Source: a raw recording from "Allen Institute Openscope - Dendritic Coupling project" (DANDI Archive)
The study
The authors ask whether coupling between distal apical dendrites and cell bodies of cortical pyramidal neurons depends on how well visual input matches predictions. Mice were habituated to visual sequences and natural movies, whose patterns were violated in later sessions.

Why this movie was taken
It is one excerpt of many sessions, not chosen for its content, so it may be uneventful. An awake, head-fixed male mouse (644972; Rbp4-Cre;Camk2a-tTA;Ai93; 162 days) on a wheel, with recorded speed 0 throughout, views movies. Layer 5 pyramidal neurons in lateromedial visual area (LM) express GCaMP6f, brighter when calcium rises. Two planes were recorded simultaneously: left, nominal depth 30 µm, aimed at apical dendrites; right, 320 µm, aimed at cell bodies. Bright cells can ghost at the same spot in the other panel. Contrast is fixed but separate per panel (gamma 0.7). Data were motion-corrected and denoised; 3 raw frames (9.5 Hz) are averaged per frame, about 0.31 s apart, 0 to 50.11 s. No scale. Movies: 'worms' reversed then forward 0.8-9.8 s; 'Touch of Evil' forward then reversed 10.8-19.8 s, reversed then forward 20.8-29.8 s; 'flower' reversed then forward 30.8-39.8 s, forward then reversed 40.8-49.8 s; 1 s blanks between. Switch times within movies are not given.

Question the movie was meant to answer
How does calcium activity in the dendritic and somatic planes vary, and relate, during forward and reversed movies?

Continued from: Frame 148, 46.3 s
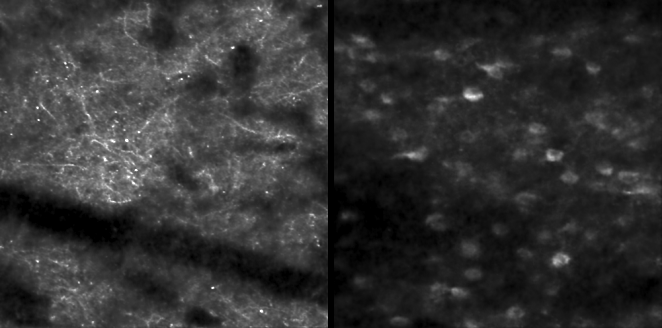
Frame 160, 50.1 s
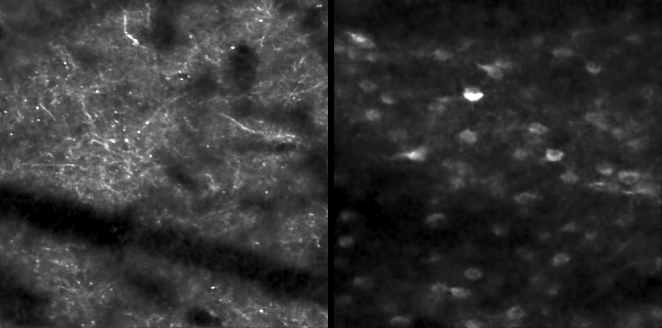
Single layer 5 neurons fire strongly in turn, each with a brief candidate partner in the tuft plane, as "flower" ends. The 46.3 s burst is largely over by 47.0 s: the cup-shaped soma dims, the round soma more gradually, and the beaded tuft segment fades. At 48.2 s a ring-like soma flares as a short, straight tuft stretch lights up, and both drop by 48.8 s. That stretch lies on the straight branch that rose at 14.2 s with the earlier round soma, which is silent now, so neither soma is firmly tied to it.

The cup-shaped soma then saturates the display from 49.5 s, probably through sustained spiking. A long tuft branch, only faintly raised from 46.3 s, peaks at 49.8 s with it but dims by 50.1 s. The soma's weaker bursts at 43.2 and 46.3 s barely moved this branch, so either only strong bursting reaches it or the match is chance. The beaded segment stays dark, further favouring the 46.3 s round soma as its partner.

A hooked tuft segment and the tapered cell begin to rise at 49.8 s and, with another soma, are brighter at 50.1 s, in the blank. Their rise starts as the movie ends, too early for a clear offset response. None of these pairs mirror each other, so ghosting is unlikely; back-propagation and shared drive both remain possible.

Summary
Layer 5 pyramidal neurons in LM combine inputs near the soma with inputs to a superficial tuft; in other work, back-propagating and dendritic spikes couple the two. Here, in a stationary mouse, strong activity was sparse and passed between small sets of cells, usually within a second or two. Beneath it, the faint background of both planes waxed and waned together (r about 0.9), and discrete events clustered on its crests, as at 1.3, 8.2, 14.2, 16.4, 21.7, 28.7, 36.2 and 46.3 s. A shared drive is likely, although a common brightness change is not excluded.

Some soma-tuft matches repeated and some did not. A compact soma and a tuft cluster rose together at 22.1, 24.3-24.6 and 35.0 s; another soma and two distant tuft segments at 1.3, 36.2 and 38.8 s; a third and a vessel-side segment at 12.3-12.6 and 34.3 s; a fourth and segments beyond the broad vessel at 0.0, 21.7 and, weakly, 41.0 s. By contrast, a fork flared at 0.0, 8.2 and 32.5 s with no consistent deep partner, and the round soma usually surged without the straight branch it rose with at 14.2 s. The arbor at 35.6 s was the most striking tuft event, best matched by one soma. Several deep cells burst at 14.8 s with little tuft response. Thin branches generally dimmed before somata, probably because they clear calcium faster. One soma began rising in a blank (10.1-10.4 s), so not all activity was driven by the movies.

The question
Partly answered. Calcium in both planes varies as brief, selective events, and tuft and somatic events coincide more than when one plane is shifted in time (event-count r 0.53; 95% of shifts below 0.13). Four pairings recurred, which is better evidence than any single coincidence, yet the field-wide fluctuation could synchronise unrelated cells, no branch was traced to a soma, and 0.31 s sampling cannot show which led. Other events stayed largely in one plane (17.3 and 36.9 s deep, 32.5 s superficial). Forward and reversed playback cannot be compared: switch times are unknown, each ordering appears at most once per clip, and no consistent difference emerged. Nor does one excerpt test prediction mismatch.

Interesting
1. The edge soma surged with tuft segments at 3.8 s and, partly, at 28.7 s, but not at 17.3 or 36.9 s; the cup-shaped soma matched a long branch only in its strongest burst, at 49.8 s. In mouse V1, about 40% of layer 5 somatic events fade before the tuft (PMC6974354), so coupling may vary with burst strength, but the tufts may also belong to other cells. Confidence is low. Sparse labelling with a traced apical trunk, imaged at several depths, would separate these.

2. The same forked and hooked branches lit at 0.0, 8.2 and 32.5 s, and no deep cell was active all three times. In V1 almost all tuft events also appear in the soma (PMC6974354), so a soma outside the deep plane is likelier than isolated dendritic spikes. The repetition is clear, its cause uncertain. Tracing that tuft to its soma, then blocking NMDA receptors or calcium channels locally, would test it.

3. The field-wide fluctuation, also present in another session of this mouse and in another animal, accompanies many of the coincidences. It could reflect arousal or network state despite the still wheel, or a shared optical change. Pupil or face recording, and a calcium-insensitive marker imaged in both planes, would decide, and would show how much soma-tuft coincidence remains once it is removed.

